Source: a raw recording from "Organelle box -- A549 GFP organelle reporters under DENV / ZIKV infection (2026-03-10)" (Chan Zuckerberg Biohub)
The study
Live A549 human lung adenocarcinoma cells, each well carrying one GFP-tagged organelle marker, were imaged in 3D every 6 hours on a spinning-disk confocal in two uninfected wells, one Dengue-infected well and one Zika-infected well. With the ACTB marker there are 31 uninfected, 16 Dengue and 15 Zika fields.

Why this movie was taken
It is one uninfected control field (well A3) from this collection, filmed for comparison with infected wells and not chosen for what it shows. Left: GFP-tagged ACTB, a marker for the actin cytoskeleton, as a maximum projection that may not span the whole cell depth. Right: label-free phase, one plane, reconstructed from brightfield. Scale 0.353 µm per pixel. There are only 4 frames, at 0, 6, 12 and 18 h after the first; filming began a few hours after virus was added to the infected wells. Cells can move, divide or detach unseen between frames. GFP is reduced in size and shown at gamma 0.7 with fixed contrast; the brightest parts can saturate. Bleaching, drift and focus are uncorrected. No channel reports infection, and fields of one well may overlap.

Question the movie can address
What do the GFP-ACTB signal, cell shape and cell coverage look like over 18 h without virus, and do they change?

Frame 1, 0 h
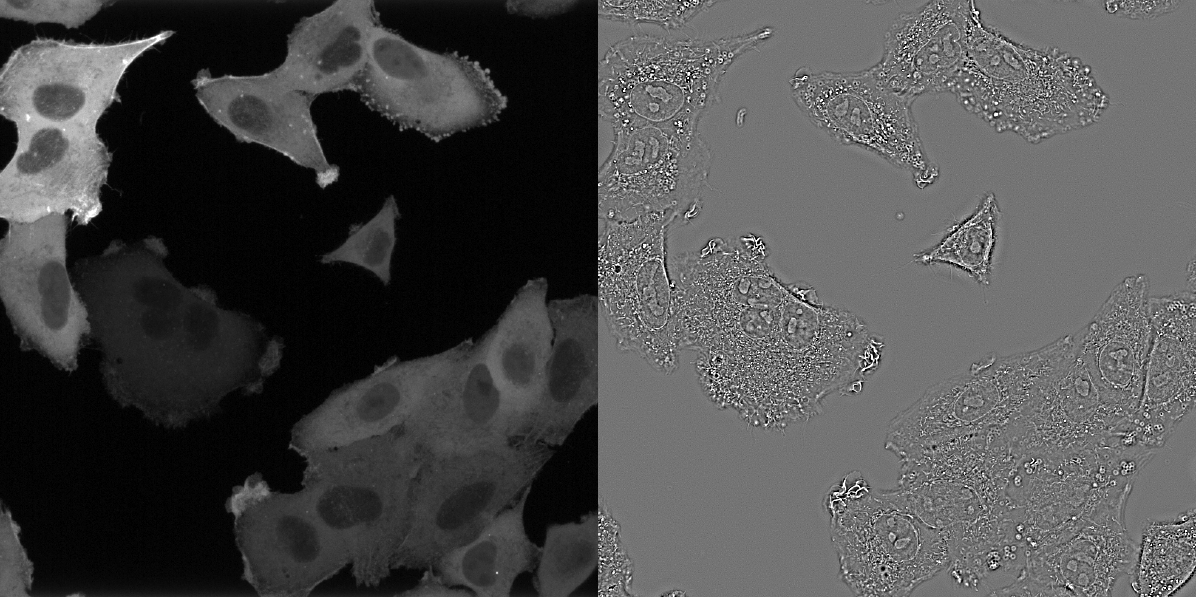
These A549 lung carcinoma cells are attached and spread below confluence, in islands with open substrate between them. Beta-actin cycles between soluble monomers and filaments: assembly at the membrane pushes out lamellipodia, ruffles and filopodia, while myosin-pulled bundles tension the cortex and draw in the rear. GFP-ACTB reports both pools, so the haze filling each cytoplasm is probably largely unpolymerised actin plus fine meshwork, and nuclei look darker, consistent with the known export of actin from the nucleus.

Filament-rich structures stand out at free edges. Ruffles crown several margins and match folded membrane in phase, fine protrusions or retraction fibres fringe the bright pair of cells, and smooth concave borders run between anchored corners, as expected of a cortex under tension. Few thick stress fibres are resolved. Brightness differs widely between neighbours, probably reflecting tagged-actin expression more than total actin. The dimmest cell is very broad and shows three nuclear profiles, suggesting multinucleation, perhaps from failed cytokinesis or fusion; a small triangular cell sits alone.

Phase shows intact nuclei with nucleoli and granular cytoplasm, and no cell is clearly rounded for mitosis or dying. This virus-free baseline will show how much shape, actin signal and coverage vary on their own over 18 h.

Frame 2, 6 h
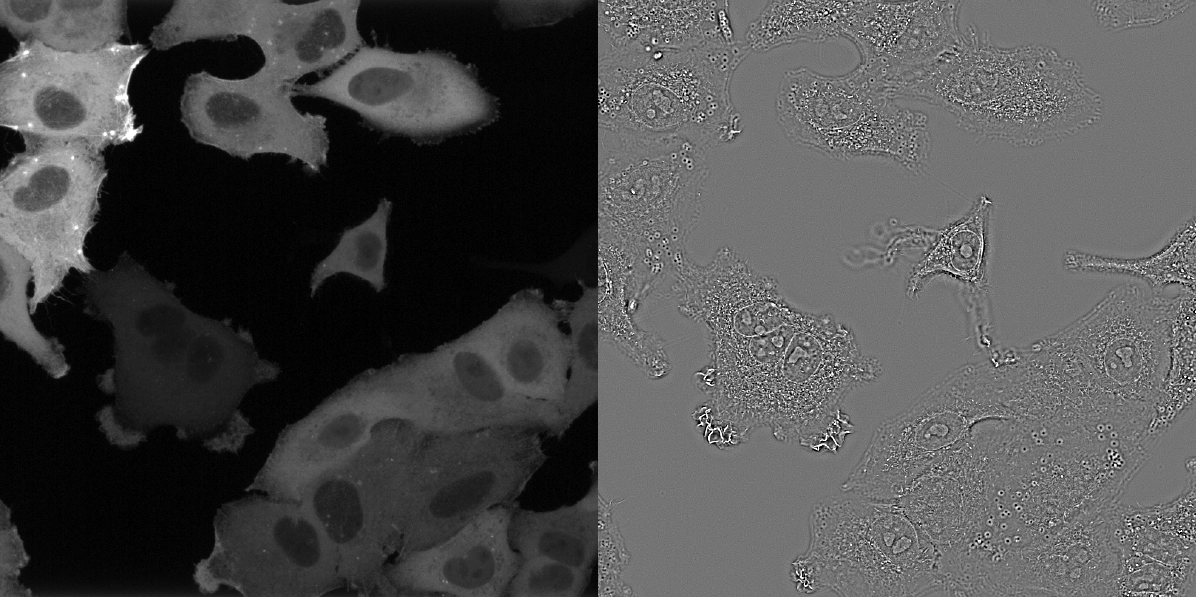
The cells keep migrating and reshaping without virus, and they cover somewhat more of the substrate, about 54% of the field by GFP-ACTB against 49% at 0 h. The bright pair has drawn apart, each nucleus now in its own cell with a clear boundary between them. The lower cell has advanced, trailing or extending fine actin-rich fibres, while its dimmer neighbour is now long and tapered.

The broad dim cell has probably repolarised: its upper ruffles are largely gone, large new ones crown its lower margin, and its nuclei have shifted roughly 9 µm toward that side, consistent with branched-actin assembly building a new front. Its three nuclei remain clustered, which strengthens the case for multinucleation. In the upper group, two cells have pulled partly apart but stay linked by thin strands, and a pointed corner has become a broad, rounded edge.

The small triangular cell has hardly moved, yet phase shows wavy processes beside it with little GFP-ACTB, perhaps thin membrane extensions or loosely attached material. A tapering cell that is plain in phase but almost lacks GFP-ACTB now reaches in above the lower island, so the marker under-reports some cells. Relative brightness persists between recognisable cells, supporting stable expression differences. No mitotic rounding or death is evident.

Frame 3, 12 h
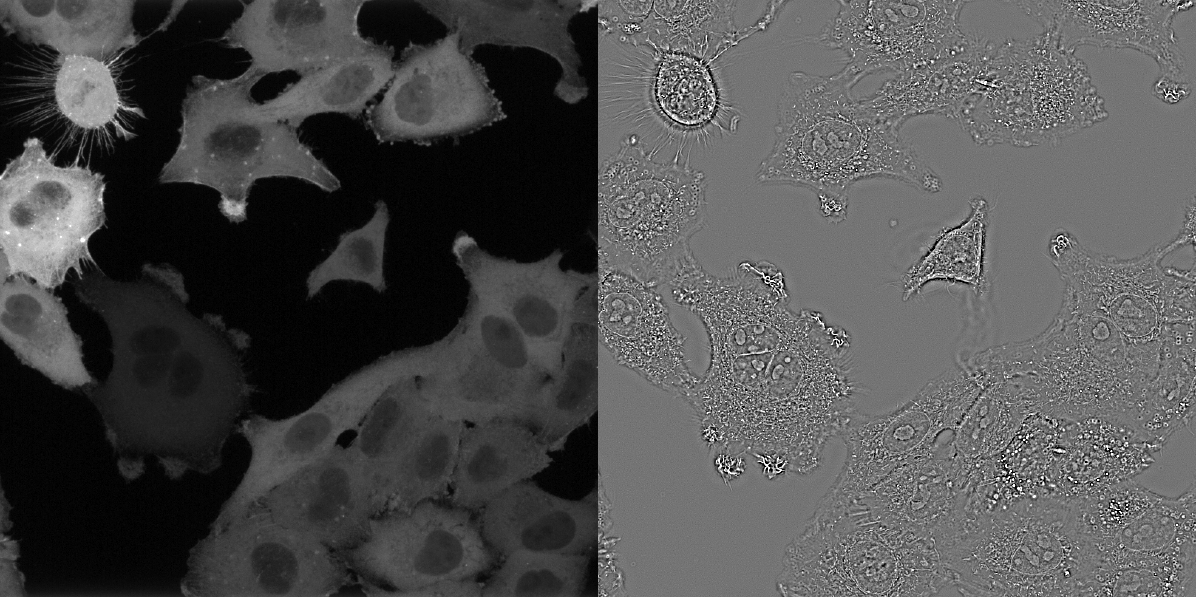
The bright upper cell has entered mitosis, the first clear rounding in this field. Its body has pulled in to a compact sphere with a sharp phase rim, while actin-rich retraction fibres radiate to where it was spread and attached. In other cells such fibres guide spindle positioning and daughter respreading [PMC7614879]. The dark nucleus is gone: GFP-ACTB fills the cell except for an irregular central patch, probably condensed chromosomes after nuclear envelope breakdown. Intact fibres and the absence of blebbing argue against death.

The three-nucleus cell again ruffles along its upper edge as well as its lower one, so protrusion is not confined to one front. Its nuclei have nevertheless continued toward the lower side, about 15 µm from their 0 h position, so it still creeps that way while spreading again.

Cell number is rising. The upper group has gained an elongated cell whose pale nucleus resembles that of the bright cell beside it, so these may be daughters of an unseen division. One upper-group cell has become star-shaped, with concave edges and a ruffling tip. The lower island holds more small cells, including an adjacent granular, thicker pair that could be recent daughters, though arrival is possible. Coverage reaches about 60%. The triangular cell remains in place, but its wavy processes have largely gone.

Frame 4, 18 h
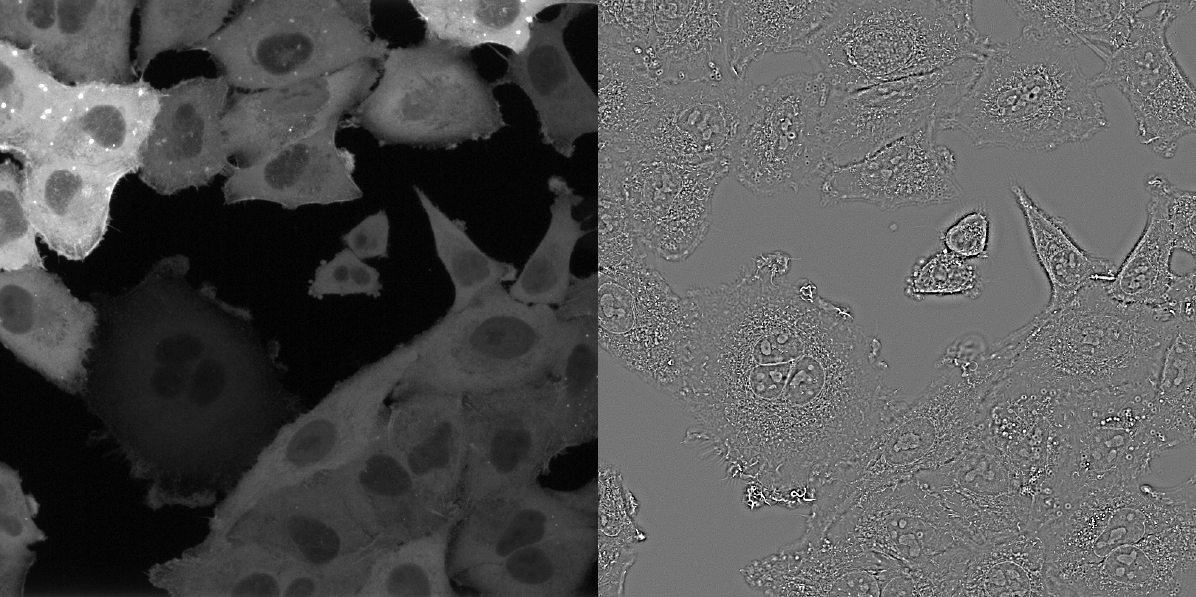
The mitotic cell has probably completed division and respread: its sphere and retraction fibres are gone, and flat, bright cells with intact, dark interphase nuclei occupy that region. Two are plausible daughters, but the bright neighbour also moved, so lineage is uncertain. The uppermost carries the most conspicuous GFP-ACTB puncta, perhaps actin-coated vesicles or tagged-protein clusters; such puncta were present from 0 h and are not clearly denser now.

The lone triangular cell has been replaced by two small, touching cells, most simply its daughters: together they cover about 550 µm², close to its 510 µm² at 12 h, with similar brightness. The lower one is fringed by rounded blebs and has two small nuclear profiles, so late mitotic exit, abnormal division or early damage all remain possible.

The three-nucleus cell has spread by about a third, to 4,300 µm², and still ruffles at opposite sides. Its typical signal falls by about a third while its summed projected signal barely changes, so thinning explains the dimming better than loss of tagged actin.

Upper cells have closed many of the gaps between them, and two dark-nucleus cells near the star-shaped cell's position may be its daughters. Two tapered cells now project from the lower island, joined by a thin refractile strand, so they may be sisters or simply in contact.

Without virus, then, cells multiply or arrive and spread: coverage rises from about half to nearly three quarters of the field over 18 h, with no field-wide collapse of actin organisation.

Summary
A549 cells move and reshape by assembling actin at protruding edges while a contractile cortex and adhesions set where the rest of the cell holds or retracts. GFP-ACTB reports soluble and filamentous actin together; here a cytoplasmic haze dominates, with enriched ruffles, fringes and puncta and few resolved stress fibres. At 0 h, spread cells form islands below confluence. By 6 h the bright pair has separated and the three-nucleus cell ruffles mainly at its lower margin; by 12 h it ruffles at opposite sides, yet it creeps roughly 15-18 µm toward the lower side over 18 h. Also at 12 h, one bright cell is rounded in mitosis, held by actin-rich retraction fibres. At 18 h that sphere is gone and flat, bright interphase cells occupy its region, probably including daughters. The lone triangular cell, nearly stationary until 12 h, has become two small touching cells, and the upper cells have closed many gaps. Visible nuclei rise from about 20 to about 35, through division and probably arrival, so migration, spreading and proliferation continue without virus.

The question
This movie answers the question for one field. All four frames show diffuse GFP-ACTB with actin-rich edges and dark interphase nuclei, and large brightness differences between cells that mostly persist where a cell can be recognised. Individual shapes and contacts change strongly: separation at 6 h, mitotic rounding at 12 h, gap closure and two cells in place of the triangular one at 18 h. Coverage rises at every step, about 49, 54, 60 and 72% of the field by GFP-ACTB, and phase texture gives the same trend. Three other uninfected fields also rise, by 14 to 26 percentage points, so the gain is not peculiar to this one. Exact values depend on threshold, very dim cells are under-counted, and cells cross the field edges. No general rounding, detachment or loss of actin organisation is visible. Six-hour gaps hide most intermediate events, and one field cannot show a virus effect.

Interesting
1. The three-nucleus cell keeps its clustered nuclei, spreads and ruffles for 18 h without visibly dividing. Its area grows from about 3,000 to 4,300 µm², mostly after 12 h, while its summed projected signal stays nearly constant, so its late dimming is probably thinning. It could be a viable product of failed cytokinesis or fusion; its origin is unknown. A membrane marker, DNA stain and long-term lineage imaging would test this.

2. The triangular cell's apparent daughters are small, and the lower one has rounded blebs and two small nuclear profiles. Division is the simplest explanation, but abnormal segregation, early damage or a newly arrived cell remain possible. In another field of this well, two small touching cells lose their boundary and end as one cell with several nuclear profiles, so failed separation or fusion can occur without virus. My confidence in division is moderate, in abnormality low. Imaging every few minutes with a chromatin marker and a caspase reporter would separate these.

3. Bright GFP-ACTB puncta occur in the brightest cells from 0 h and look most conspicuous in one of them at 18 h, but their density does not clearly rise. They could be actin-coated vesicles, adhesion-linked actin or tagged-protein clusters; their presence is clear, their identity is not. Phalloidin with endosomal and adhesion markers, compared across expression levels, would test this.

